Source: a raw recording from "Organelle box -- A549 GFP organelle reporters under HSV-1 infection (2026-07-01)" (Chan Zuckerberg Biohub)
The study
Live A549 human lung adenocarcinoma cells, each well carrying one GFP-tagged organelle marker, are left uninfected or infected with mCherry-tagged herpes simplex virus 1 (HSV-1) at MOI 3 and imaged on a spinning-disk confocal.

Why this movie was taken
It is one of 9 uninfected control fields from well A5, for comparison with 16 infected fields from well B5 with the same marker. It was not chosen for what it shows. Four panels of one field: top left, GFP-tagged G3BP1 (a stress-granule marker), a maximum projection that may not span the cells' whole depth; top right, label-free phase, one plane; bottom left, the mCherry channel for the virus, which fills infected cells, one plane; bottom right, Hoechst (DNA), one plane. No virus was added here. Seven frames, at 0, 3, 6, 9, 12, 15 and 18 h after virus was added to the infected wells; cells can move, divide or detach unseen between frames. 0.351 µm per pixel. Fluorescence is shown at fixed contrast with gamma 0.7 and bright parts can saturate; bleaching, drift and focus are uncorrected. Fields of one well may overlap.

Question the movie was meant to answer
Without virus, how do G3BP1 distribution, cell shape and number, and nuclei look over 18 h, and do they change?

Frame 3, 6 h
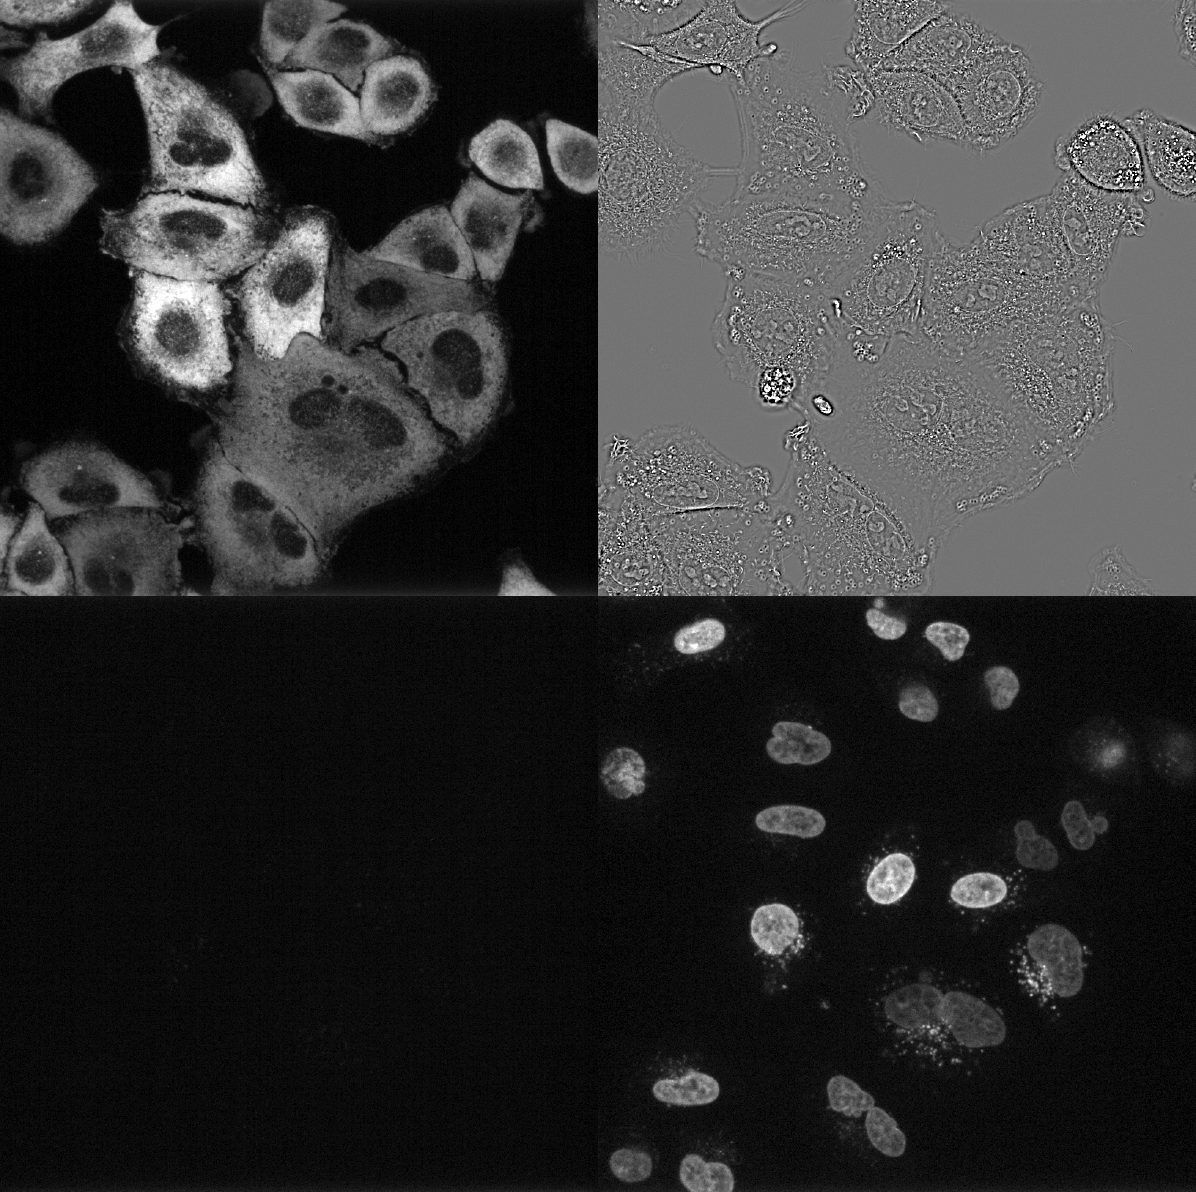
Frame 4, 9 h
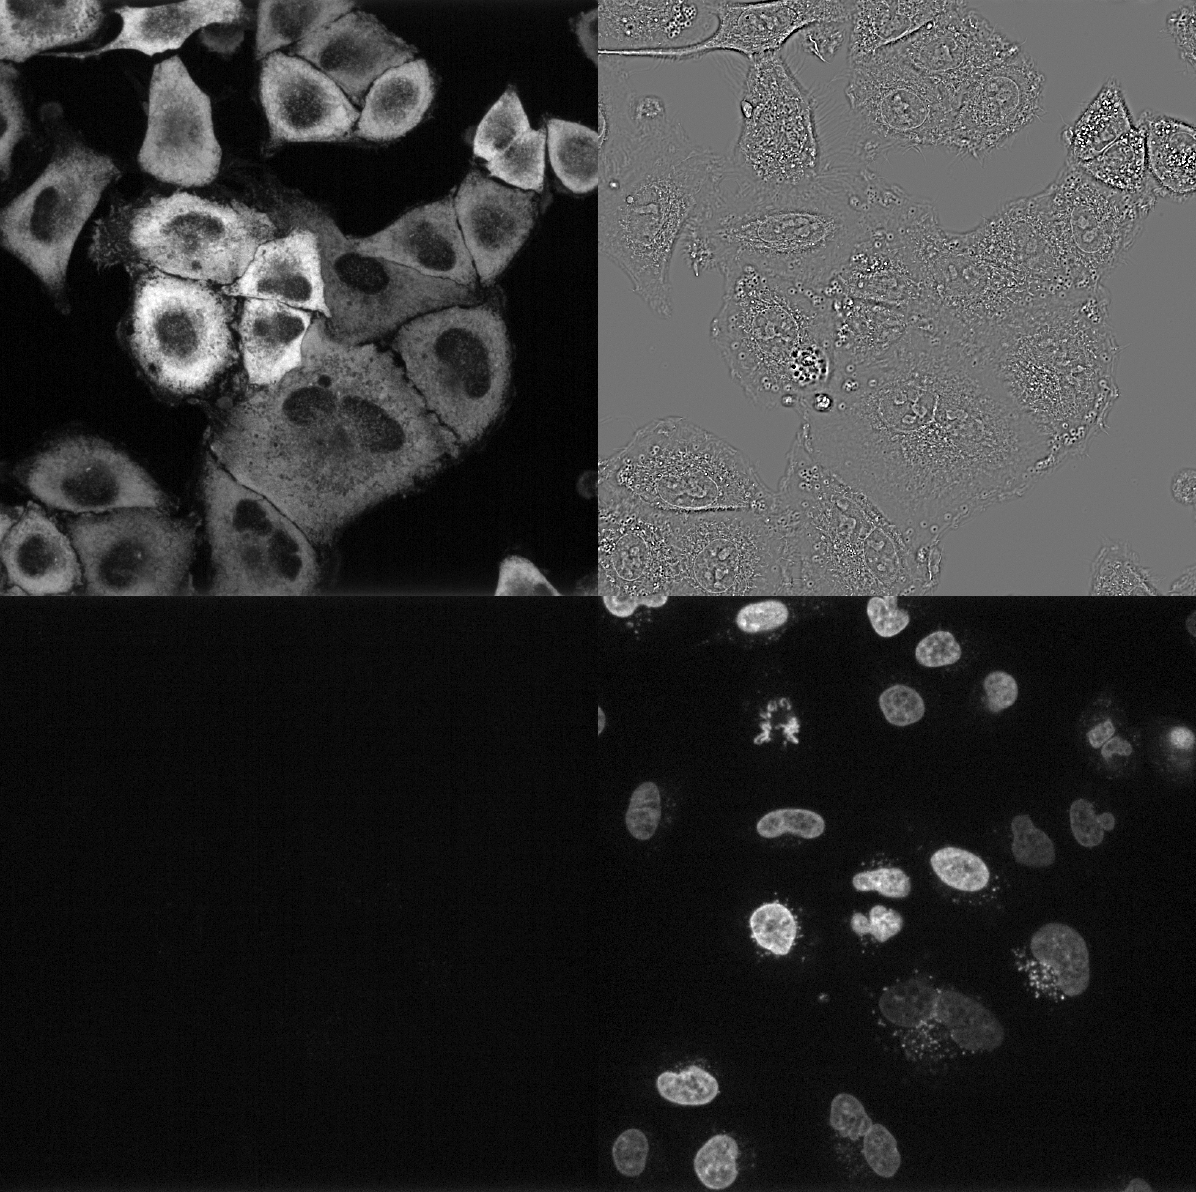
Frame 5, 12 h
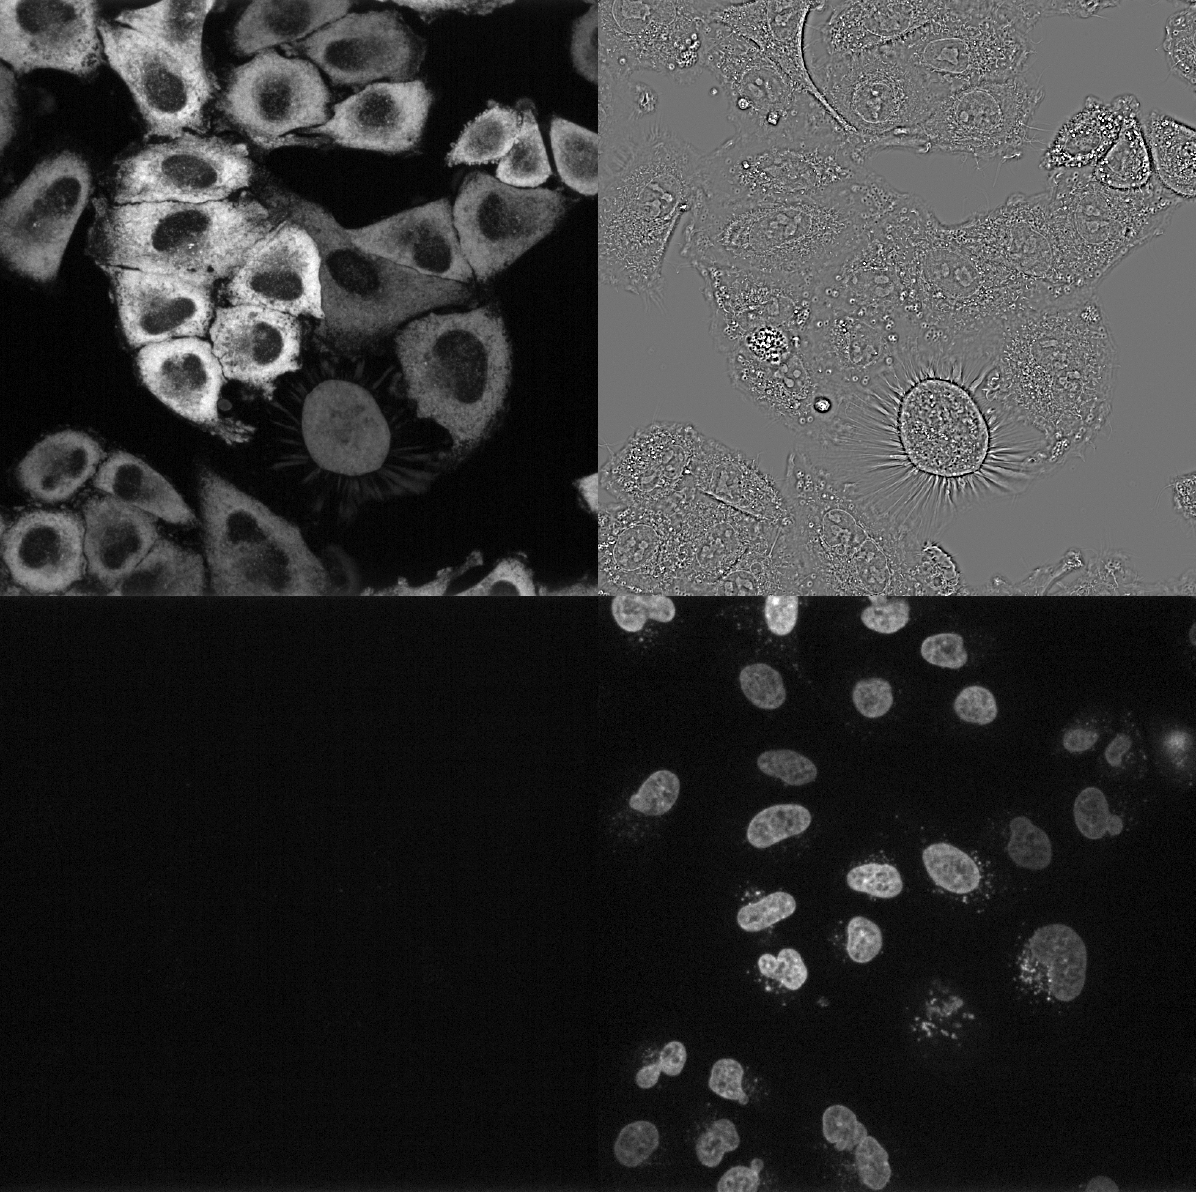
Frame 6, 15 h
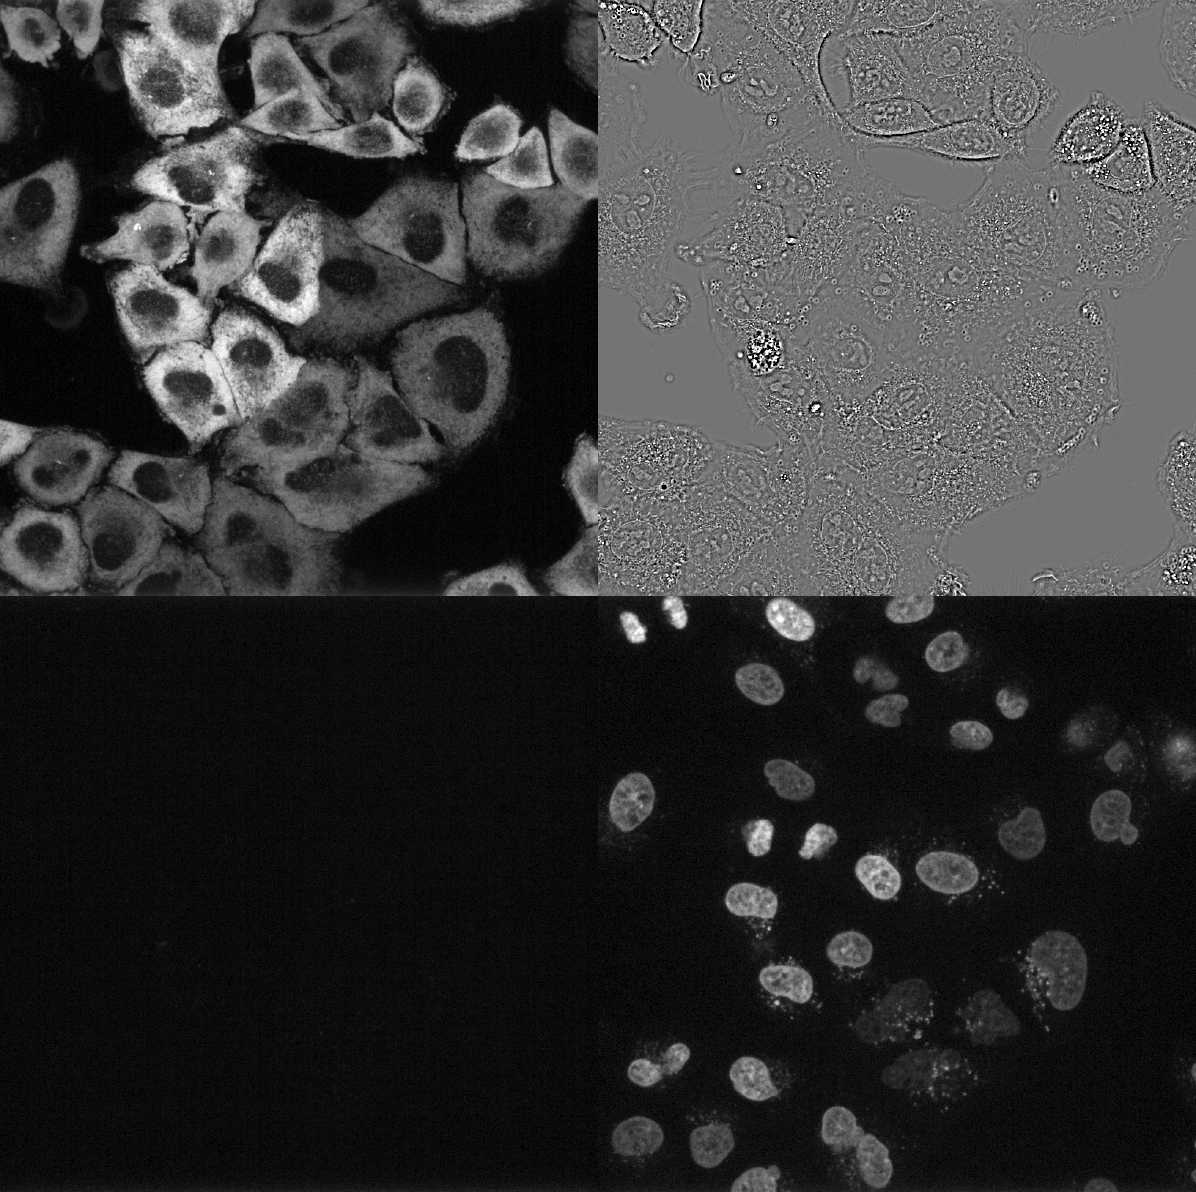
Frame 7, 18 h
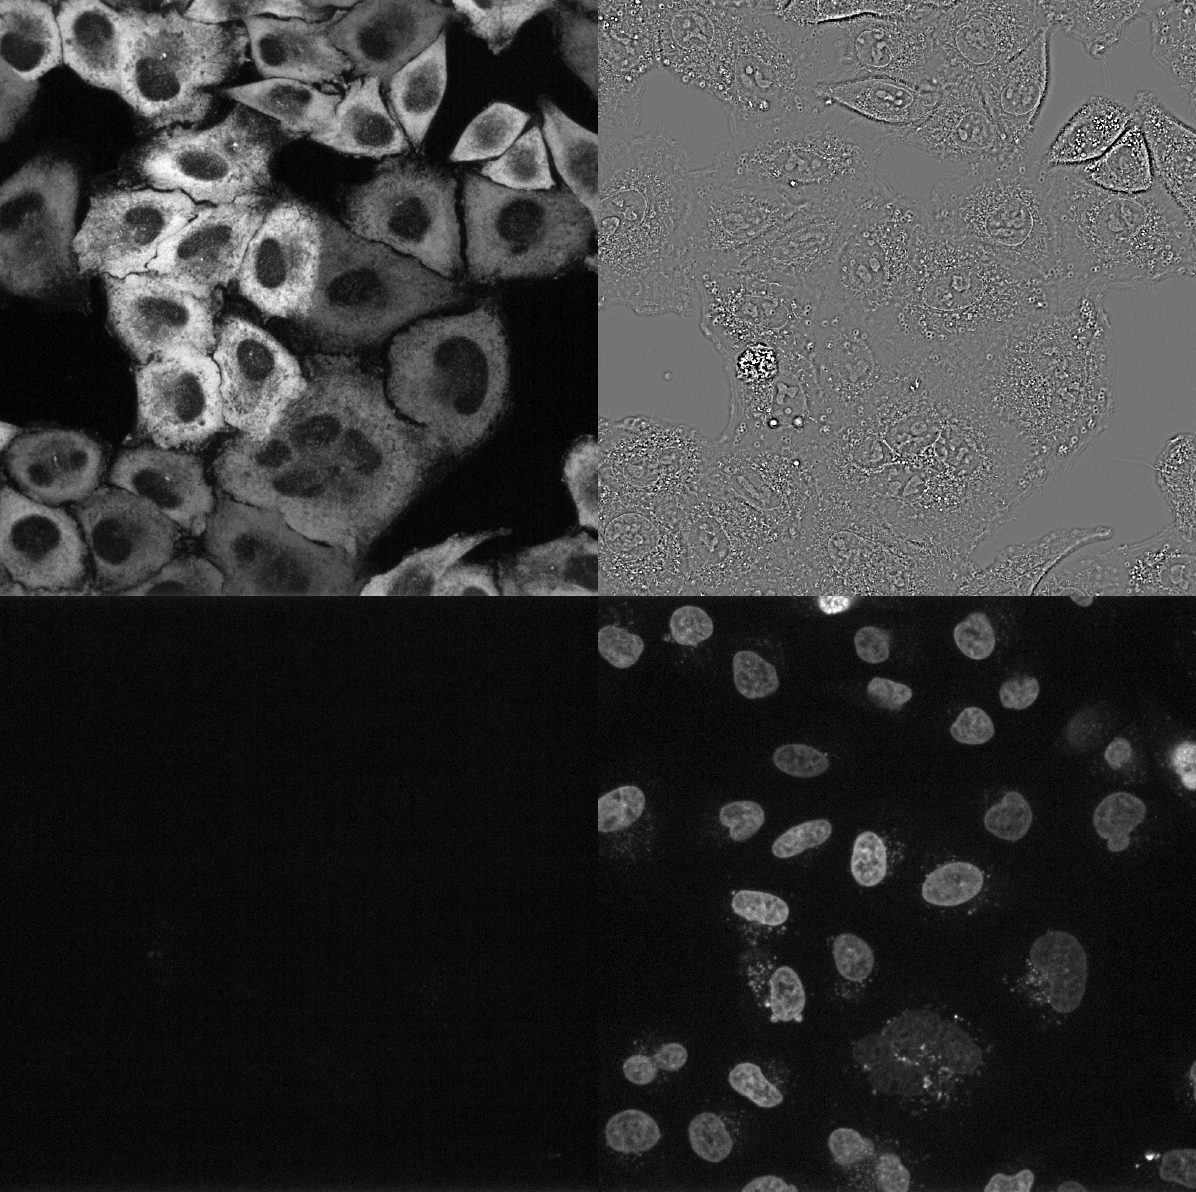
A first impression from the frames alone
A binucleate giant rounds up, splits into three lobes, then becomes one cell with about four nuclear areas. Seen: two nuclei through 9 h, a tethered ball at 12 h, three lobes at 15 h with one fully bordered and two sharing G3BP1, and at 18 h one continuous cytoplasm with about four G3BP1-excluding areas around a common centre. The upper-left lobe already held several nuclear areas at 15 h. Known: extra centrosomes can build multipolar spindles, and multipolar divisions often fail or rejoin. Inference: multipolar mitosis, uneven furrowing and furrow regression, raising ploidy and nuclear number. The unusual point is that a lobe that looked closed by 15 h was open again by 18 h. That means either a thin hidden bridge or true fusion of a separated daughter.

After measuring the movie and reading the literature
Giant cell splits in three, then rejoins
In an uninfected lung cancer culture, one giant two-nucleus cell rounded up, appeared as three lobes at 15 h, and by 18 h was again one spread cell with about four clustered nuclear areas, most simply explained by a failed multi-way division.

This rests on one cell in one field. What could not be tested comes first: no spindle, centrosome or membrane marker exists here, chromosomes are unresolved at 12 h, and 3 h gaps hide the division itself. Also against the first reader, the lobe called fully bordered was not shown to be closed.

The visible sequence is real. A dim, spread cell has two large adjoining nuclei from 0 to 9 h. At 12 h it is a smooth ball held by retraction fibres, the usual look of a mitotic cell. At 15 h three lobes meet near one point, each with nuclear material. At 18 h one spread cell holds about four nuclear areas packed together. Nuclear area was about 970-1120 µm² before division, 1304 µm² in three groups at 15 h, and 1207 µm² in one cluster at 18 h, so no group is missing.

Border dips: upper-left|right went from 0.55 at 15 h to 0.85 at the same place at 18 h. Right|bottom was 0.79 at 15 h, clear at both ends but near 1 in its middle, and 0.96 at 18 h. Upper-left and bottom were already joined. At 18 h a true neighbour border read 0.23, so blur does not explain the loss. Could projection do so? Sliding the old borders inside the 18 h cell found matches only along nuclear edges; over the cytoplasm tested the best was 18% of the length. Cells overlapping in the maximum projection, or borders of a new shape, are not fully excluded.

Best explanation: multipolar, probably tripolar, division with incomplete cytokinesis and furrow regression (about 85%). Spindle shape, a residual bridge and ploidy are inferred. True fusion (about 8%) and hidden separate cells (about 5%) remain.

None of four other fields (three uninfected) showed the sequence by eye; about a dozen mitotic figures are visible in the uninfected ones, but only one was followed closely, so no rate follows. That one, in A_5_3, gave two daughters whose border lasted at least 6 h.

The record has no paper. The sequence is already published: PMC4891019 filmed multinucleated lung carcinoma and RPE-1 cells dividing into two to four, then fusing, including a tripolar telophase ending as one multinucleated cell. PMC13325660 attributes polyploidy in spontaneously tripolar cells to cytokinesis failure. PMC3208627 links p53 loss to multipolar mitosis of tetraploid cells. What is left is one example in untreated A549, a reminder that a virus-free control field can contain a multinucleate giant.

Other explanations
1. True fusion of a fully separated daughter with its sisters: about 8%. For: two well-formed border stretches on the right lobe at 15 h. Against: its right|bottom border is weak mid-length, and complete abscission followed by fusion within 3 h is less simple. A sub-resolution bridge cannot be seen, so not excluded.
2. Separate cells still present at 18 h, overlapping or with borders hidden by projection: about 5%. For: GFP is a maximum projection; only rigid copies of the old borders were searched, in limited cytoplasm. Against: dips lost at the old sites while a true neighbour border reads 0.23 in the same frame; best moved border in cytoplasm 18%; one 15 h border was already open; single-plane Hoechst and phase show one nuclear cluster.
3. Mistaken identity across 3 h gaps: about 2%. Against: same place, dim G3BP1 and Hoechst, neighbours, and similar nuclear area.
4. Light or Hoechst stress as the cause: untestable here; it would be a cause, not a different event.

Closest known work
Nearest: PMC4891019 (opened). Chrysotile-treated RPE-1 and LC-HK2 (human lung carcinoma) cells in time-lapse: multinucleated cells enter multipolar mitosis, divide into 2-4 daughters, often followed by fusion into bi- or multinucleated cells. By caption, Fig 3C: one multinucleated cell gives four that fuse to one; Fig 3E: a tripolar telophase gives three cells, two fuse, then cytokinesis fails leaving one multinucleated cell. Fusion after the bridge seemed resolved is also reported. Same: the whole sequence. Differs: asbestos, other lines, finer time steps. Left as new: only one example in A549 with no virus or fibres.

PMC13325660 (opened at passages): spontaneous tripolar mitosis; about 75% of one class of tripolar cells polyploid, attributed to cytokinesis failure during or after tripolar mitosis and confirmed by live imaging (Fig S8a,b by text). Same: spontaneous, polyploid end. Differs: MCF10A used in its chromosome imaging; no A549 passage found.

PMC3208627 (opened at passages): cytochalasin-induced binucleated tumour cells, including H1299, mostly enter mitosis; p53 loss raises multipolar mitosis in tetraploid cells. 

PMC6721694 (opened at passages): heat-induced cytokinesis failure and fusion make polyploid cells that divide multipolarly, in MGC-803 and MCF-7.

PMC9957731 (not opened; abstract): polyploid giant cancer cells with restitution multipolar endomitosis.

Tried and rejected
Widest-path connectivity between lobes: rejected, seeds on edges and paths could leave the cell. Cheapest dark-valley routing: rejected, routes ran through nuclei and around the cell. Integrated Hoechst as ploidy: rejected, one plane that dims. First moved-border search had a best hit of 49% without a nuclear check; the repeat showed the best hits lie on nuclear edges. Kept: hand-traced dip test with same-frame controls. An attempt to count mitoses gave only a rough visual tally.

